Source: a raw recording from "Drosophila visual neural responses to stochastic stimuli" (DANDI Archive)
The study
The authors image motion-detection neurons in the optic lobe of living flies by two-photon microscopy during visual stimulation, and alter ion channel expression in single cell types to ask how input timing sets the speed tuning of motion detection. T4 (light edges) and T5 (dark edges) are direction-selective; T4 receives excitation from Mi1 and Tm3, and inhibition from Mi4 and CT1.

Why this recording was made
It is one of many, across manipulated and control flies, and was not chosen for what it shows. This female overexpresses the potassium channel slowpoke in Mi1; GCaMP6f in T4 and T5 brightens as calcium rises. Left: fluorescence, fixed contrast. Right: dF/F against each pixel's 25th percentile in this clip, -43.6% (black) to +318.5% (white), dim pixels damped. The clip covers 0 to 59.69 s, raw frames 1-780 of 12762, four averaged per frame (about 0.31 s), using the stated 13 Hz; the file's series header says 3 Hz, taken to be an error. Smoothed by 1 px, enlarged 2x. Frames appear already motion-corrected, so black margins and jumps can occur; stripes or uniform flicker are probably stray stimulus light. Scale, orientation and the stimulus shown are unknown.

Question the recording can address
Does T4/T5 calcium signal change during this minute, and if so where and when?

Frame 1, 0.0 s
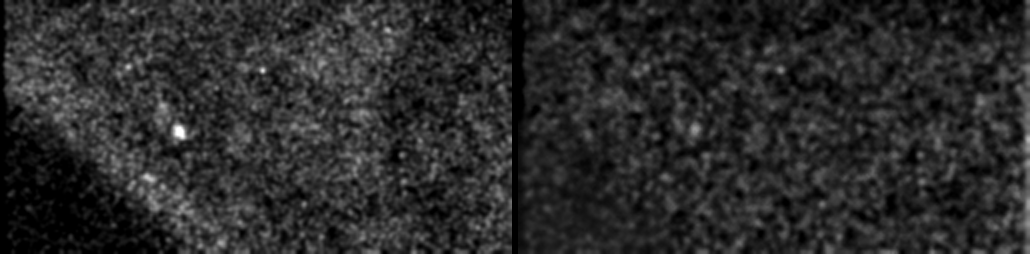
T4 and T5 neurons, which compute the direction of motion in the fly's optic lobe, are close to their resting calcium level here. Other work shows that T4 dendrites in the medulla compare inputs from neighbouring points in visual space, with Mi1 and Tm3 carrying fast excitation and Mi4 and CT1 inhibition, so relative timing decides which direction and speed drive the cell. T5 does the same for dark edges with a different set of inputs, and both send axons to the four direction-specific layers of the lobula plate.

In this fly, Mi1 makes extra slowpoke, a calcium-activated potassium channel that probably speeds Mi1 repolarization and so alters the timing of T4's excitation. T5 should be less directly affected. A single clip without a control cannot show that effect; it can show only when and where calcium rises.

GCaMP6f gives a dim, grainy signal across the neuropil, which ends at a sharp border with unlabelled space. One compact spot is much brighter in raw fluorescence but barely raised in dF/F, so it is probably a process or varicosity rich in indicator or resting calcium. No group of terminals stands out from photon noise, and the layers cannot be assigned.

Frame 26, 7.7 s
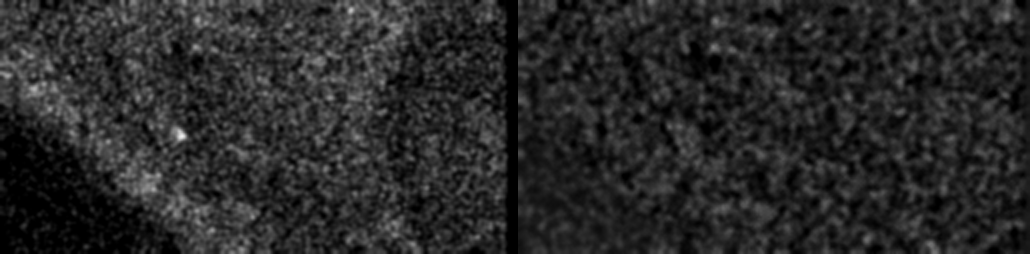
T4 and T5 stay near resting calcium through these first 8 seconds. Apart from a slight, broad brightening in the first half second, perhaps a response to the screen or scan starting, no patch or layer of the neuropil rises beyond the grain in dF/F. A strong GCaMP6f response usually lasts several hundred milliseconds and, when a moving pattern drives many T4 or T5 cells, fills a whole stretch of neuropil; none occurs here.

Light reaching the unlabelled space is low and steady, so the screen is probably dark and unchanging, which gives motion detectors nothing to compare. Quiet here says nothing about slowpoke in Mi1.

The bright spot stays in place with only small fluctuations, supporting a stable, indicator-rich process over a calcium transient. The neuropil also keeps a brighter strip along its border and a dimmer zone on the far side, probably reflecting the density of labelled processes. The early dF/F rise at the field's edge comes from the shifting motion-correction margin.

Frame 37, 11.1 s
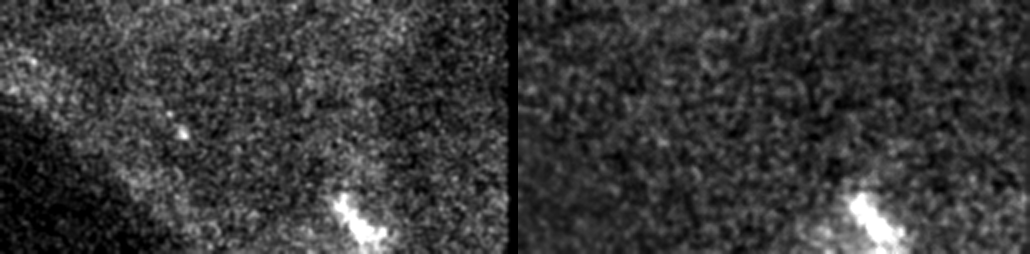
A local group of T4 or T5 processes, probably T4, has just produced the first clear calcium response of the recording. The neuropil is at rest at 10.5 s; a small focus appears at the field's edge at 10.8 s, and by 11.1 s GCaMP6f is intensely bright there in one elongated patch, near the top of the dF/F scale, with a weaker halo. So fast a rise is expected for strongly depolarized neurons admitting calcium through voltage-gated channels.

Stray light gives a likely cause. Even the unlabelled space has been brightening slowly since about 9.5 s, as if a light edge were sweeping across the screen, and T4 cells respond to moving brightness increments (PMC5582866). That slow, uniform rise is not calcium, but the sharp local patch on top of it is.

The rest of the neuropil stays quiet and the stable bright spot barely moves, which argues against tissue displacement. Because T4 and T5 are arranged retinotopically, the edge has probably reached the small part of visual space these cells view. Its direction is still unknown.

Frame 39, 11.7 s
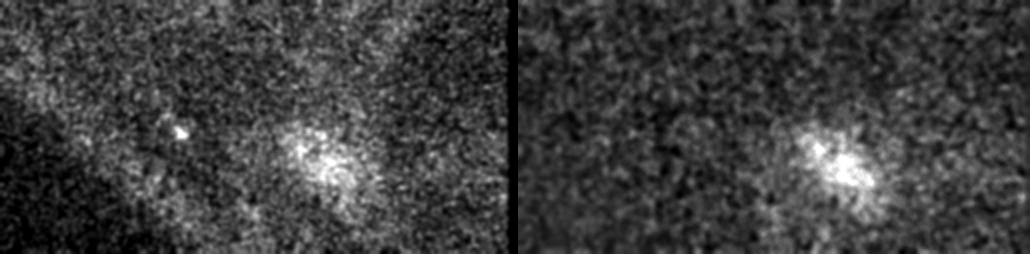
The active zone is moving through the neuropil: GCaMP6f fluorescence rises deeper in from the edge of the field while the first site falls back toward rest. At 11.4 s the intense patch extends inward, and by 11.7 s it is a broader, grainy cloud with its long axis still roughly parallel to the neuropil border. The stable bright spot keeps its place, so the tissue has not shifted.

Neighbouring T4 processes are probably being recruited in sequence, as retinotopic cells would be by a moving light edge; light reaching the unlabelled space is still climbing, so the sweep is under way. The first site keeps only about a fifth of its signal between 11.4 and 11.7 s. This is quick but within reach of the indicator, since related GCaMPs release calcium at up to about 5 per second at room temperature (PMC5138832), and it suggests each cell is driven only briefly.

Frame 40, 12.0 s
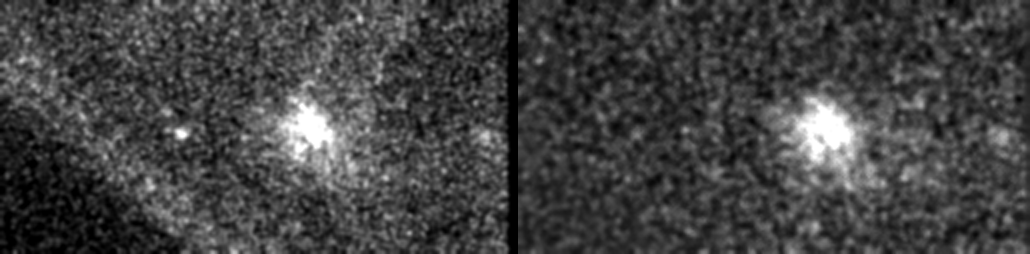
Calcium is now highest at a new site further into the neuropil, overlapping only the inner end of the previous cloud. GCaMP6f there climbs to the top of the dF/F scale by 12.0 s, while the outer end of the cloud falls almost to background within the same 0.3 s. The small stable process and the neuropil border hold their places, so the tissue has not shifted.

The steady one-way advance, while light from the screen keeps rising, fits a moving light edge recruiting retinotopically neighbouring T4 cells one group after another, each briefly depolarized. The active zone is now compact and roughly round, so its earlier elongation along the border is weak evidence by itself for a single direction layer. A small focus in the dimmer zone also flashes at 12.0 s, apart from the main path, so a few processes elsewhere probably respond too. The direction of the stimulus in visual space and any slowpoke effect cannot be inferred.

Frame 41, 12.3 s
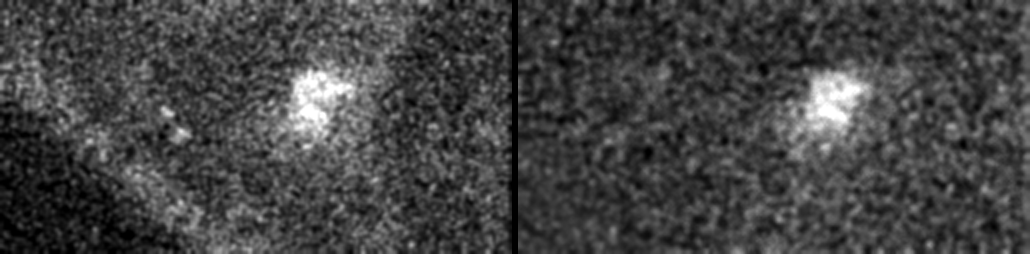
The wave of activity keeps advancing: the bright zone has dimmed a little and split into two lobes, and its centre has shifted a short way further from the neuropil border by 12.3 s. Its upper part overlaps the 12.0 s site, while the lower flank has fallen most of the way to background. The small stable process beside it and the border hold their places, so whole-tissue motion does not explain the shift.

The lobes are probably two neighbouring groups of T4 processes, with the overlap still clearing calcium: the 12.0 s site keeps about two thirds of its signal. A trailing side that fades over a few tenths of a second behind a front moving at constant pace is what sequential, brief excitation of retinotopic neighbours would give. A faint speck beside the stable process has been seen at this spot before, so it is probably a second small indicator-rich varicosity.

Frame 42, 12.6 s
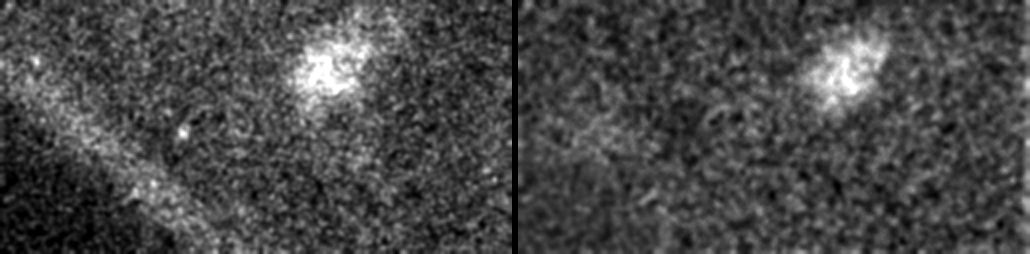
The bright zone has again moved a short step in the same direction, away from the neuropil border, and become larger and grainier. By 12.6 s its two lobes have merged into a loose patch that overlaps the 12.3 s site and reaches outward, while the lower flank has fallen nearly to background. The small stable process has not moved, so the tissue has stayed in place. The next neighbouring T4 processes have probably been recruited, with GCaMP6f still clearing calcium behind them.

A second region is joining in. Part of the strip along the border is brighter in raw fluorescence, by roughly a quarter to a half after allowing for stray light, with a broad dF/F haze over it. This is probably a calcium rise in labelled processes there, driven by the same sweep, although one sample cannot exclude a focus change. The companion speck beside the stable process is faint here, as expected of a small varicosity close to the edge of focus.

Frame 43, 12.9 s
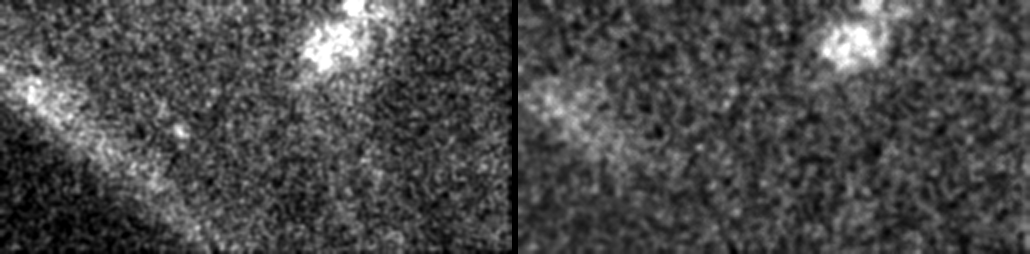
T4 or T5 processes in the strip along the neuropil border are now clearly raising their calcium while the main active zone moves on. The haze seen there at 12.6 s is stronger at 12.9 s: GCaMP6f along one stretch of the strip is about 80% above rest after allowing for stray light, and the rise is advancing along the strip in the same direction as the main wave. Its size, growth and movement make noise or a focus change unlikely.

The main zone has shifted again in the same direction, its trailing side falling toward background, and a second bright focus has appeared at the field's edge ahead of it. Two separate bands active during one sweep of light fit a moving edge that crosses the same part of visual space for both. The strip may be another set of terminals or a different neuropil holding T4 processes, but its identity, and the layer of the main path, cannot be told from this view.

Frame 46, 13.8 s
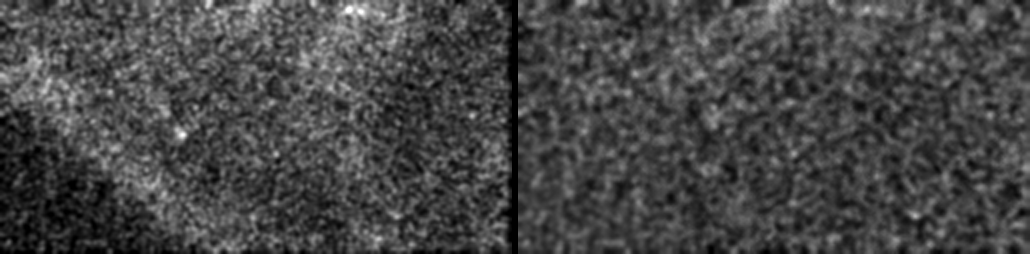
T4 or T5 processes wind down over this interval as the episode that began at 10.8 s runs out of the field. The main active zone reaches the field's edge at 13.2 s, having crossed most of the field in about 2.5 s at a steady pace, and then fades there over several hundred milliseconds, as calcium is extruded and GCaMP6f releases it. The focus at that edge is still well above rest at 13.8 s, so it is residual calcium as well as a labelled process.

The strip along the border peaks at 13.2 s, nearly double its resting fluorescence, and fades by 13.8 s. Meanwhile weaker activity spreads as a diffuse band from the strip toward the field's edge, where another site between the two paths is bright at 13.5 and 13.8 s. The sweep is therefore still recruiting neighbours.

Light in the unlabelled space levels off near 13.8 s, just as these responses end. A light edge finishing its sweep would explain both, so the drive was probably T4's.

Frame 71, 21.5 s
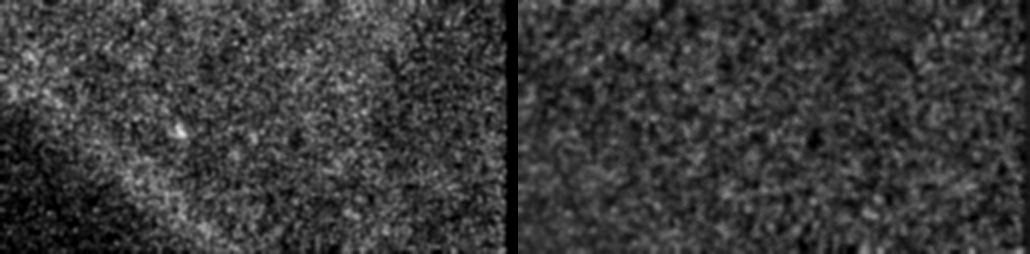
T4 and T5 return to resting calcium and stay there for about seven seconds. The last faint residue at the field's edge clears by about 14.8 s, and after that GCaMP6f shows no patch or strip of neuropil rising above the grain in dF/F; the border strip does not become active again.

Light in the unlabelled space stays at its new, higher level until about 21 s, so the screen is probably uniformly bright and still. Silence under steady bright light shows that these cells respond to the edge's passage rather than to brightness itself, as expected of motion detectors. At the end of the interval the stray light is just starting to fall.

The stable process and a small companion beside it look brightest at 15.1 s, and the companion returns at several later moments in the same place, supporting a second indicator-rich varicosity moving slightly in and out of focus. The focus at the field's edge is gone by 15.1 s, so its late signal was residual calcium.

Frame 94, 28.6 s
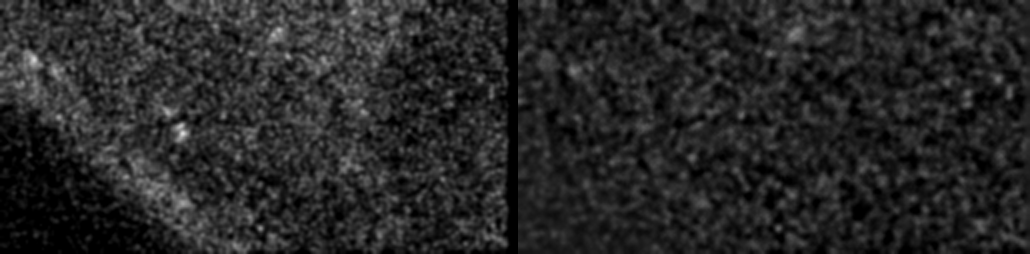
A second local group, probably T5 this time, raises its calcium, and activity again travels along the path used in the first episode. Light in the unlabelled space falls between about 21 and 25.5 s, as if a dark edge were sweeping the screen, and T5 cells respond to brightness decrements (PMC5582866). A faint streak at 23.4 s becomes a focus at 23.7 s; by 24.0 s the peak is a compact patch further along, and by 24.6 s weaker activity lies beyond it, in the same direction as before.

The 24.0 s site then fades in place over about two seconds, as expected when drive stops and GCaMP6f unbinds calcium. T4 and T5 terminals with the same preferred direction share one lobula plate layer, so one path used for both edge types points to such a layer. The border strip does not join.

Weak foci persist beside the path from 25.8 to 27.1 s and at another site from 28.0 to 28.6 s, probably minor local activity. The overall dimming by 28.6 s is the loss of stray light rather than falling calcium.

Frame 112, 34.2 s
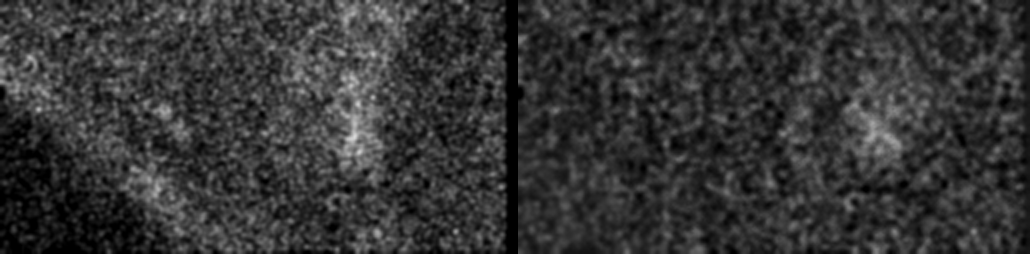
A third episode begins, and it runs the other way. T4 or T5 processes are at rest from 28.9 to 33.2 s under low, steady stray light; at 33.5 s a small focus appears at the field's edge where the first episode ended, and at 33.8 s it is bright and reaches inward as a patchy band. By 34.2 s GCaMP6f has dropped there and is moderately raised further in, along the boundary with the dimmer zone.

The stray light starts to climb again at about 33 s, so a light edge is probably sweeping the screen once more and T4 is the likelier source. Starting at the opposite end from the first episode, this wave probably answers an edge moving in the opposite direction.

The stable process is blurred at 34.2 s, so a brief focal shift may weaken or spread the patch in this sample. It does not explain the episode, because the stable process is still clear at 33.8 s when the response is already strong.

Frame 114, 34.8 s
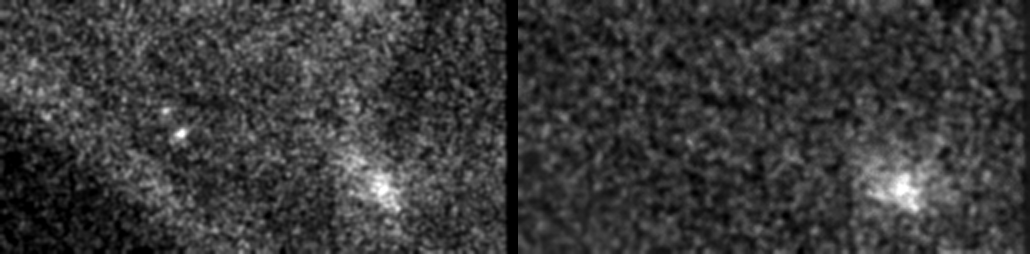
T4 processes, most likely, are now strongly active at the boundary with the dimmer zone, and the active site is travelling along that boundary away from the edge where it began. The diffuse GCaMP6f rise at 34.2 s becomes two intense neighbouring lobes by 34.5 s. By 34.8 s the peak lies a short way further along, with only a weak glow where the lobes were. The small stable process is sharp again by 34.5 s and its companion reappears by 34.8 s, so focus does not explain the growth.

Stepwise recruitment of retinotopic neighbours by a moving light edge would give this progression; the stray light is still rising. Through this stretch the path lies just beside that of the first two episodes, nearer the dimmer zone, and is travelled in the opposite direction. In other work neighbouring lobula plate layers hold opposite preferred directions (front-to-back beside back-to-front, upward beside downward; PMC5582866), so these are probably terminals in two adjacent layers. Which pair they form remains unknown.

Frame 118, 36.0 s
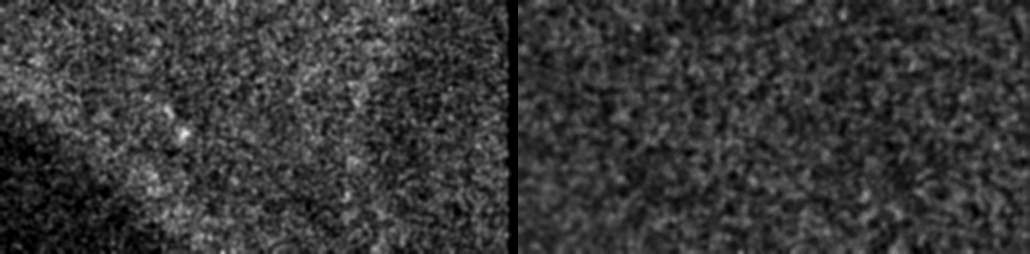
The active T4 or T5 processes at the boundary with the dimmer zone return to resting calcium, ending an episode of nearly two seconds. At 35.1 s the GCaMP6f response is weaker and broken into a few small foci, mostly over the 34.8 s site and slightly further along the boundary. By 35.4 s it has sunk into the grain, and it stays there through 36.0 s. The foci are probably individual boutons or dendritic twigs still clearing calcium.

The stable process dims at 35.1 and 35.4 s, so a focal shift may have hastened the loss. But it is bright again at 35.7 s and the response does not return, so focus alone cannot explain the ending.

Light in the unlabelled space is still rising, so the edge has probably moved on to parts of the screen these cells do not view. That the response ends before the sweep does fits small receptive fields. The border strip shows no matching rise this time.

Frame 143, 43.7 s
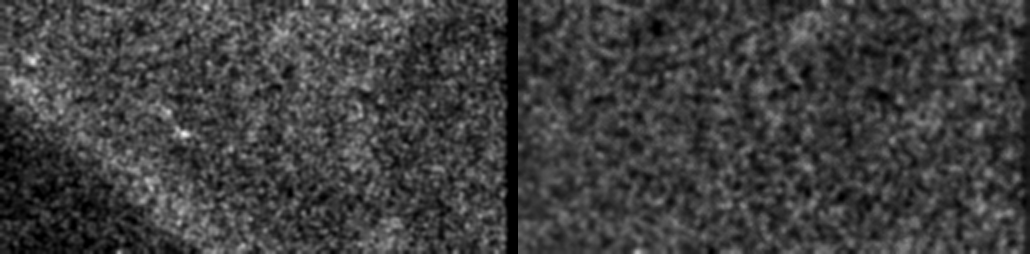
T4 and T5 stay near resting calcium for almost eight seconds after the third episode. No stretch of neuropil rises clearly above the grain in dF/F. Stray light climbs until about 38 s and then holds its high level, so the screen is probably uniformly bright and still, which gives these cells no motion to report.

The three episodes began at 10.8, 23.4 and 33.5 s, each shortly after the stray light started to change, with light, dark and light edges in turn. The first two shared one path and the third took the neighbouring path in reverse, so activity here is brief, local and probably locked to the stimulus.

The stable process blurs at 40.0 and 41.2 s and sharpens by 42.5 s, yet no dF/F patch appears, so small focal shifts do not by themselves produce such responses. A spot in the border strip recurs in place with little dF/F, probably another indicator-rich varicosity. A weak dF/F focus at 43.7 s lies where one appeared at 28.6 s, perhaps a spontaneously active process.

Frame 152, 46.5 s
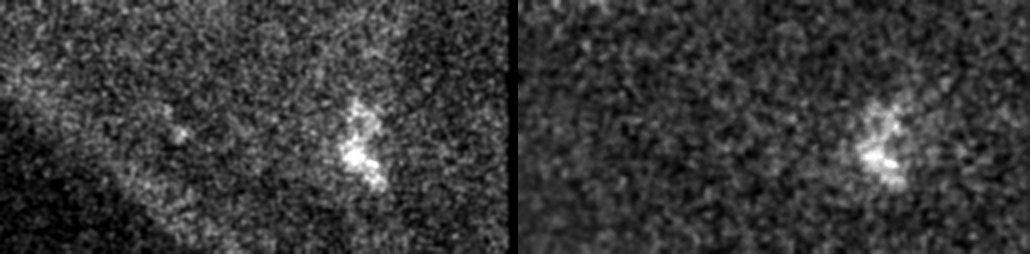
A fourth group becomes active, probably T5, again where the neuropil meets the dimmer zone, and activity spreads along that boundary. The stray light has been falling since about 45 s, as a dark edge sweeping the screen would make it do. The cells are at rest through 45.8 s. By 46.2 s GCaMP6f is raised in a compact, two-lobed patch, and by 46.5 s the peak has moved to neighbouring sites, forming a beaded chain that is probably boutons or dendritic twigs. The first site dims but stays raised, as expected if calcium clears there while the next processes are recruited.

The path and the direction of travel match the third episode, which came with rising light. A light edge followed by a dark edge moving the same way would drive T4 and then T5 terminals in the same lobula plate layer, just as the first two episodes shared the neighbouring path. Sweeps begin roughly every 12 s, so a repeating stimulus cycle is likely.

The stable process is dimmer and the border softer, but a focal shift would not produce so local a patch.

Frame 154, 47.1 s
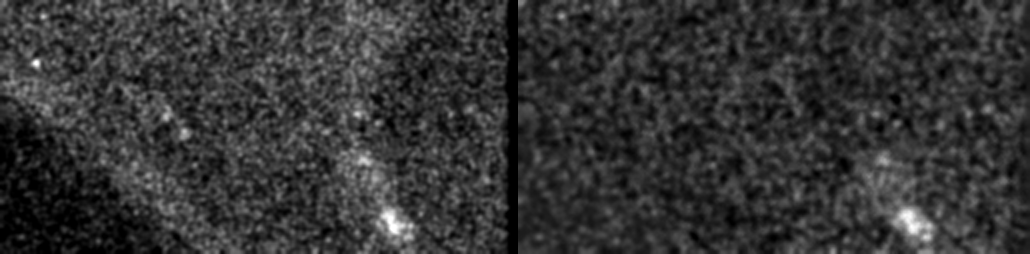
The active site keeps travelling along the boundary with the dimmer zone, away from where the fourth episode began. At 46.8 s the upper part of the beaded chain has faded and GCaMP6f peaks in two foci at its leading end. By 47.1 s the peak is one compact patch further along, near the field's edge, with little overlap, so this step is longer than the last. The stable process and its companion are in place, so tissue movement does not explain the advance.

A moving dark edge recruiting T5 neighbours in order would give this one-way progression, and the stray light is still falling. The weak glow left over the previous sites is probably residual calcium: the 46.5 s site keeps about a quarter of its peak after 0.6 s. Loss at that rate is quick but not out of reach for GCaMP6f, so each group is probably driven for only a few tenths of a second as the edge passes.

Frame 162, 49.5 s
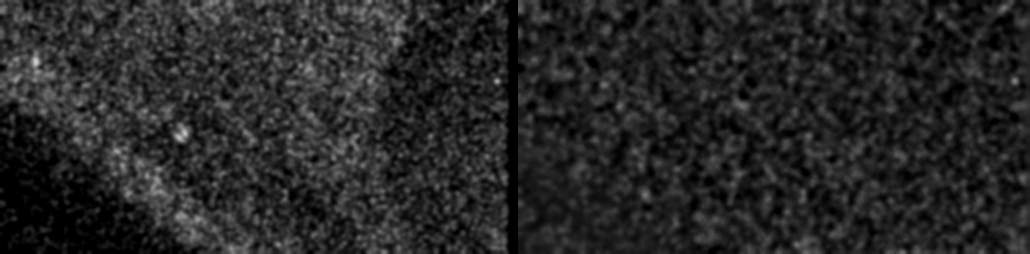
T4 or T5 processes at the end of the travelling sequence, probably T5, return to resting calcium, closing a fourth episode of roughly 1.5 s. At 47.4 s the GCaMP6f response is smaller and dimmer and sits at or just beyond the 47.1 s site, with only a faint haze over the earlier sites. By 47.7 s it is close to the grain.

This last site loses about half its signal in 0.3 s, as expected when drive stops and calcium is extruded while GCaMP6f unbinds it. The stable process is sharp at 47.7 and 48.0 s, so a focal shift is unlikely to explain the loss.

The neuropil then stays quiet through 49.5 s. A weak patch near the field's edge at 48.3 s lasts one sample only. Stray light is back at its low level by about 49 s, so the dark edge has probably finished its sweep and left a dark, still screen. If the roughly 12 s cycle holds, the next sweep should begin near 57 s and, by alternation, be a light edge.

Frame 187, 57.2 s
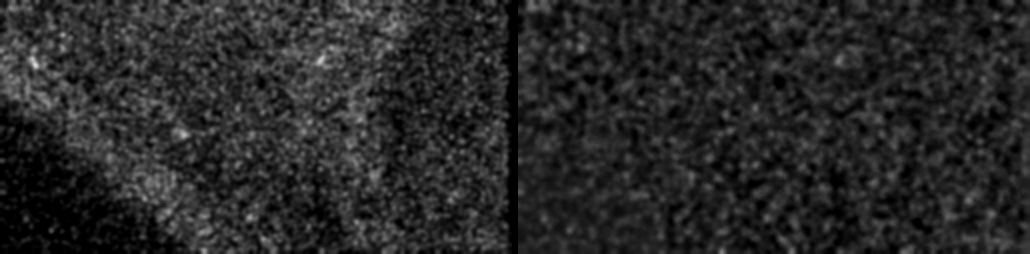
T4 and T5 stay near resting calcium until the end of this interval, more than nine seconds after the fourth episode. No patch of neuropil rises clearly above the grain in dF/F. Stray light is low and steady throughout, so the screen is probably dark and still and the cells have no moving edge to report. The silence matches the earlier waits under a steady screen, both bright and dark.

At 57.2 s a small focus brightens in raw fluorescence within the denser band beside the dimmer zone, with only a faint dF/F rise in a single sample. It could be noise or a varicosity entering focus, and is too weak to count as the start of a response.

The companion process is clearest at 53.5 s and the border-strip spot keeps recurring in place, both with little dF/F, which supports indicator-rich varicosities whose visibility varies with small focal shifts.

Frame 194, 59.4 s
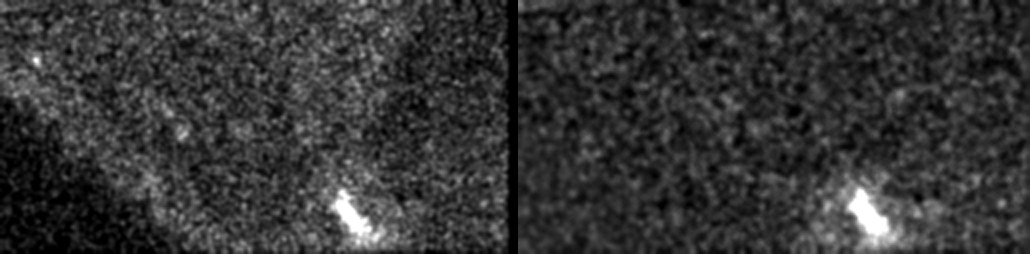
A fifth group, probably T4, raises its calcium at the field's edge, where the first episode began. The stray light started to climb at about 58 s, so a light edge is probably sweeping again. The cells are at rest through 58.8 s; by 59.1 s GCaMP6f is intensely bright in an elongated patch with a weak halo, and by 59.4 s the patch is brighter and reaches further inward, largely overlapping its first position. Strong depolarization probably spreads to neighbouring processes while calcium still accumulates. The stable process and border hold their places, so tissue movement is unlikely.

Place, shape and direction repeat the first episode, 48 s later. The sweeps since then ran light, dark, light, dark, with the first two using this path and the next two the neighbouring path in reverse. A four-part stimulus cycle of about 48 s, with light and dark edges in each of two opposite directions, would explain the return.

The direction in visual space and any slowpoke effect remain unresolved.

